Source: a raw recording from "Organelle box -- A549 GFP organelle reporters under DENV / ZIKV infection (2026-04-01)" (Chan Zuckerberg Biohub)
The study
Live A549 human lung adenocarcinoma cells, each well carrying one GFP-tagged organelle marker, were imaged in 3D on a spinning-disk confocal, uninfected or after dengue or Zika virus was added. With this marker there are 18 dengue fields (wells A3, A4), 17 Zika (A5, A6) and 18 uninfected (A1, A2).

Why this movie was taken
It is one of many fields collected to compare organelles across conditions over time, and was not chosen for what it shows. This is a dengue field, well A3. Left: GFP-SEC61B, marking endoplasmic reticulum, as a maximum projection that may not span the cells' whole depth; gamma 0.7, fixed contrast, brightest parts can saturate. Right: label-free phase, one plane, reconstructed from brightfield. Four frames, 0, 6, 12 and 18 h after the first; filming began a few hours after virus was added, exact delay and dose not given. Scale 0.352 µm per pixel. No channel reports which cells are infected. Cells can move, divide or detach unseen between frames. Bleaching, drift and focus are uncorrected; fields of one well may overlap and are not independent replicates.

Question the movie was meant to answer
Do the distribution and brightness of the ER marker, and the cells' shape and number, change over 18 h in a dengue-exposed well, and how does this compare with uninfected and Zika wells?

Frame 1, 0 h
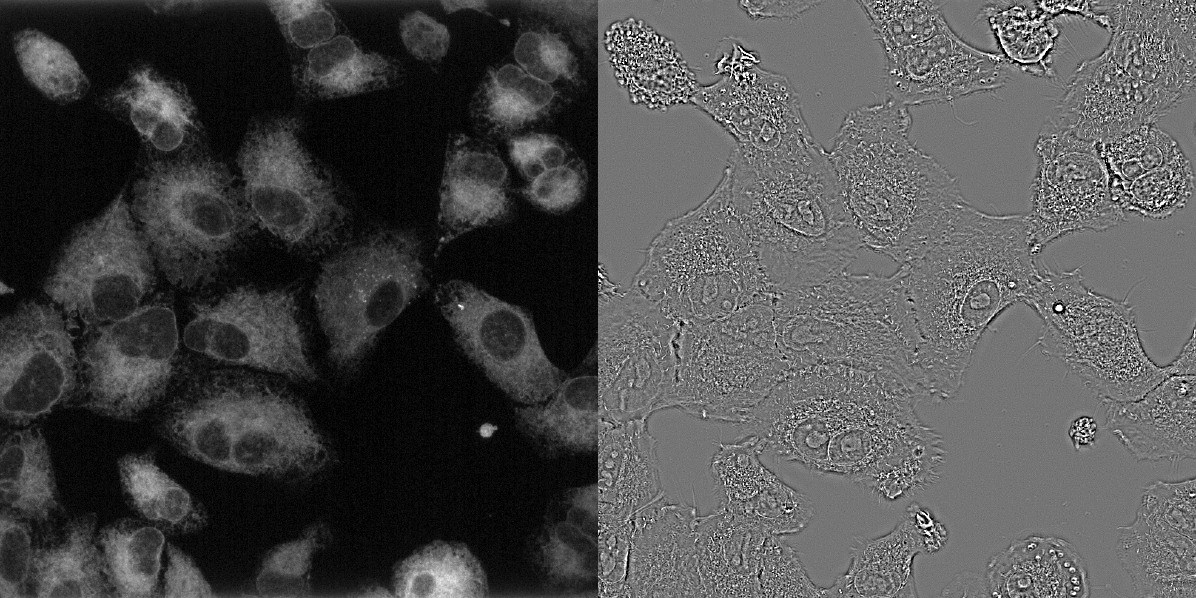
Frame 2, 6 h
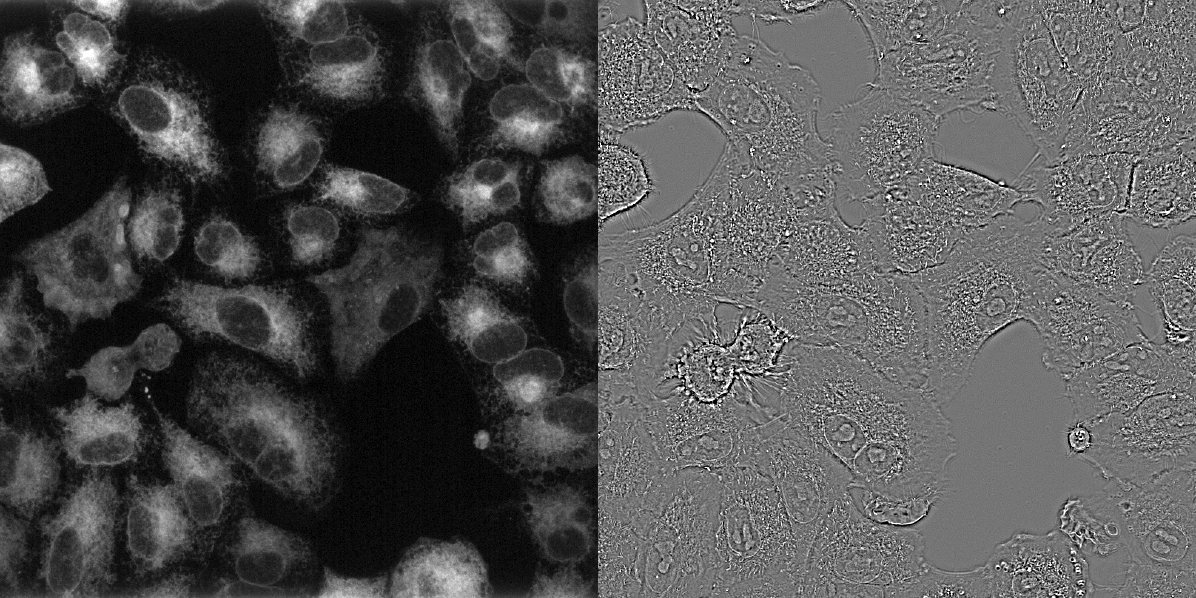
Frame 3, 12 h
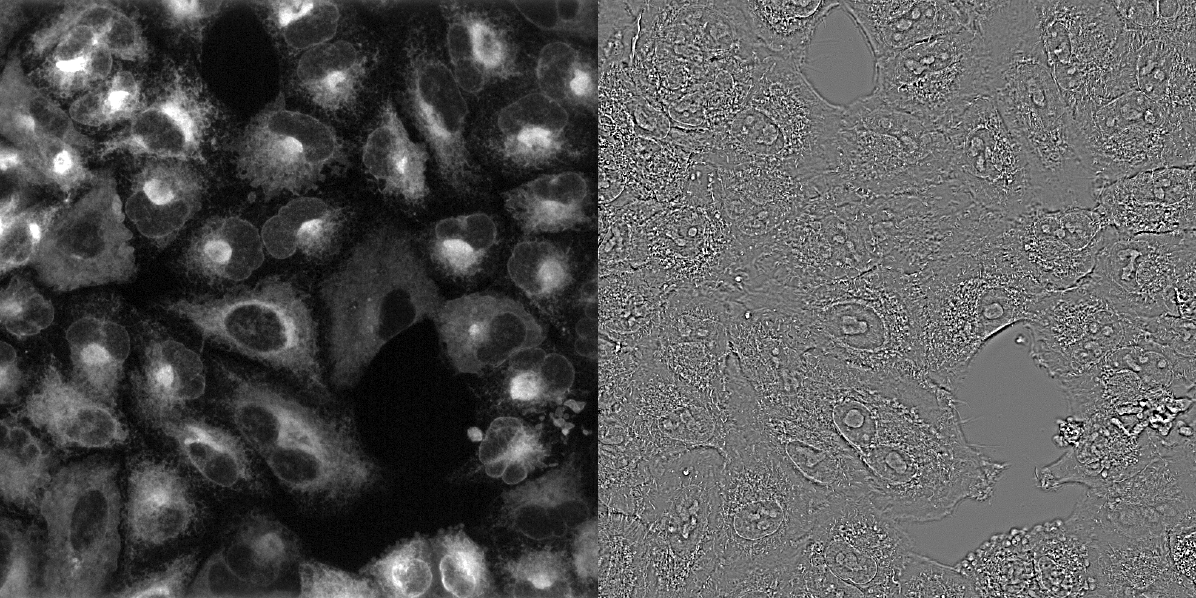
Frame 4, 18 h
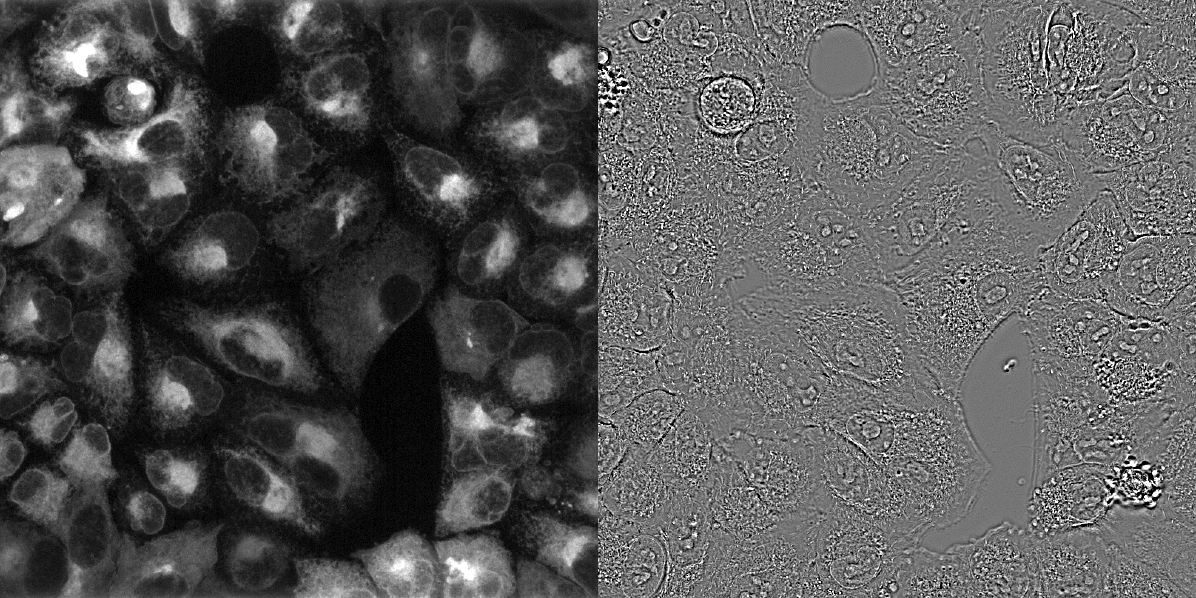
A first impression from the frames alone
Perinuclear ER masses change form after their number levels off: rounded, core-bright caps become broader, flatter-toned and angular. Frames: at 12 h several masses are rounded, with a bright core that fades outward. At 18 h, masses at matching positions look broader and more even, and some have straight edges and corners; one is nearly square between nuclear lobes. Known: straight-sided, smooth ER domains can arise from stacked or crystalloid ER, including organised smooth ER driven by weakly dimerising GFP on tail-anchored ER proteins; flaviviruses also induce convoluted or paracrystalline membranes. Inference: the masses may mature from a crowded network into ordered membrane, a second stage that a count of bright masses misses. Moulding against nuclear lobes could also give straight edges.

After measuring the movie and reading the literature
Dengue ER clumps spread, but no second stage
In this dengue-exposed field, bright clumps of endoplasmic reticulum beside the nucleus mostly looked larger and dimmer six hours later (9 of 10 hand-checked cells), but they did not become measurably squarer or more even, and the change in shape did not repeat in two other dengue fields.

The tests that decide this came out mostly against it. A rounded-to-angular change between 12 and 18 h was looked for in two other dengue movies and found in neither. The tests of mechanism - a viral marker, electron microscopy, the 3D stacks - cannot be run here.

What is seen is perinuclear crowding of the ER. Masses passing one compactness filter at 18 h number 20, 25 and 26 in three dengue movies, 13 in one Zika movie, and 0 and 4 in two uninfected movies. The uninfected cases look like diffuse, frayed network rather than discrete bodies, by eye. These are single fields, and no channel says which cells are infected.

In the main field the number of masses is level, 33 then 34. In 10 hand-checked cells, half-maximum area rose in 9, median 61 to 81 µm², peak brightness fell in 8, and the straight fraction of the outline rose in 8. That much of the reader's observation stands. But rectangularity rose in only 4 of 10, rim-to-core brightness in 4 of 10, and internal variation did not fall. Area above a fixed brightness rose in 4 to 8 of 10 depending on the level, never significantly, so falling peaks explain part of the broadening. The shape indices also respond to roughness and size, as synthetic disks and squares show.

The near-square mass has a simple geometry: at 12 h it sits in a nuclear notch, at 18 h two of its sides lie on nuclear lobes and its top is diffuse. Its rectangularity falls. Moulding is a fair reading of that cell, but across masses straight stretches were not significantly commoner beside dark regions. Squarish masses already exist at 12 h in the other dengue well, which argues against a later stage. One result leans the reader's way elsewhere: in DENV1_7 rim-to-core brightness rose in 20 of 27 tracked masses.

Maximum projection, cell turning over 6 h and a half-maximum outline could have produced much of the apparent change. Saturation touches 11 of 33 and 5 of 34 masses but not the named cells.

The nearest paper opened, PMC10754076, describes perinuclear ER aggregates that grow and merge in Zika infection, with dengue alike. Nothing established here goes beyond it. Tag-driven ordered ER is a known hazard and is not excluded as a contributor.

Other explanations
1. Ordered membrane (stacked or crystalloid ER) maturing after 12 h. For: straight fraction rose in 8/10 hand-checked cells here. Against: no rise in rectangularity or evenness, no repeat in 2 dengue movies, squarish masses already at 12 h. 0.35 µm pixels cannot show membrane order. About 6%.
2. Projection, rotation, focus and thresholding as the sole cause of the apparent shape change. For: maximum projection, cells move and turn in 6 h, half-maximum outline widens when the peak falls, larger areas raise the straight-run measure. Against: area above 0.3 and 0.4 also leans upward in the 10 cells, without reaching significance. About 18%.
3. Tag-driven organised smooth ER independent of infection. Against: 0 and 4 compact masses in two uninfected movies against 20-26 in dengue. Infection raising marker level could still contribute. Tag type unknown. About 6%.
4. Saturation. Saturated pixels touch 11 of 33 masses at 12 h and 5 of 34 at 18 h, so it can flatten some upper-left masses. Rejected for the named cells; excluding saturated masses leaves area up in 12/15.

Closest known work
Nearest: PMC10754076 (opened by passages): Zika in HeLa cells with an ER marker; large dense perinuclear ER aggregates of 50-300 µm² carrying dsRNA and viral proteins, forming from clusters that grow and merge, individual area rising with time; dengue is said to do likewise (supplement, not seen). Same: perinuclear masses of similar size that grow. Differs: cell, marker; no rounded-to-angular stage in the passages read. Left as new: nothing established.
PMC9640912 (opened by passages): live dengue reporter; perinuclear ER intensity rises over about 20 h in infected cells, not mock. Differs: intensity, not shape.
PMC11915877 (opened by passages): JEV NS1 concentrates perinuclear ER; A549 among the hosts. Differs: virus; shape over time not found.
PMC2737311 (opened by passages): organised smooth ER; says weak tag interactions on ER proteins including Sec61 were proposed to induce it, with cubic, tubular and stacked forms; its calnexin case does not need tag dimerisation. Differs: no infection.
PMC7708840 (not opened, abstract only): Zika induces dense tubular matrices in the central ER.

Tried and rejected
First segmentation included diffuse ER; a contrast, ratio, area and solidity filter replaced it. Fixed index pairing had wrong pairs (12>9, 30>12); mutual-nearest tracking also had several, seen in the gallery, so 10 pairs were kept by eye (not blinded). The correlation of edge sharpness with outside darkness is partly circular and was dropped. The straight-run and corner measures are sensitive to roughness and size. My earlier wording that compact masses were absent from uninfected movies was too strong: the filter accepts 4 in one of them. Searches found no angular second stage.

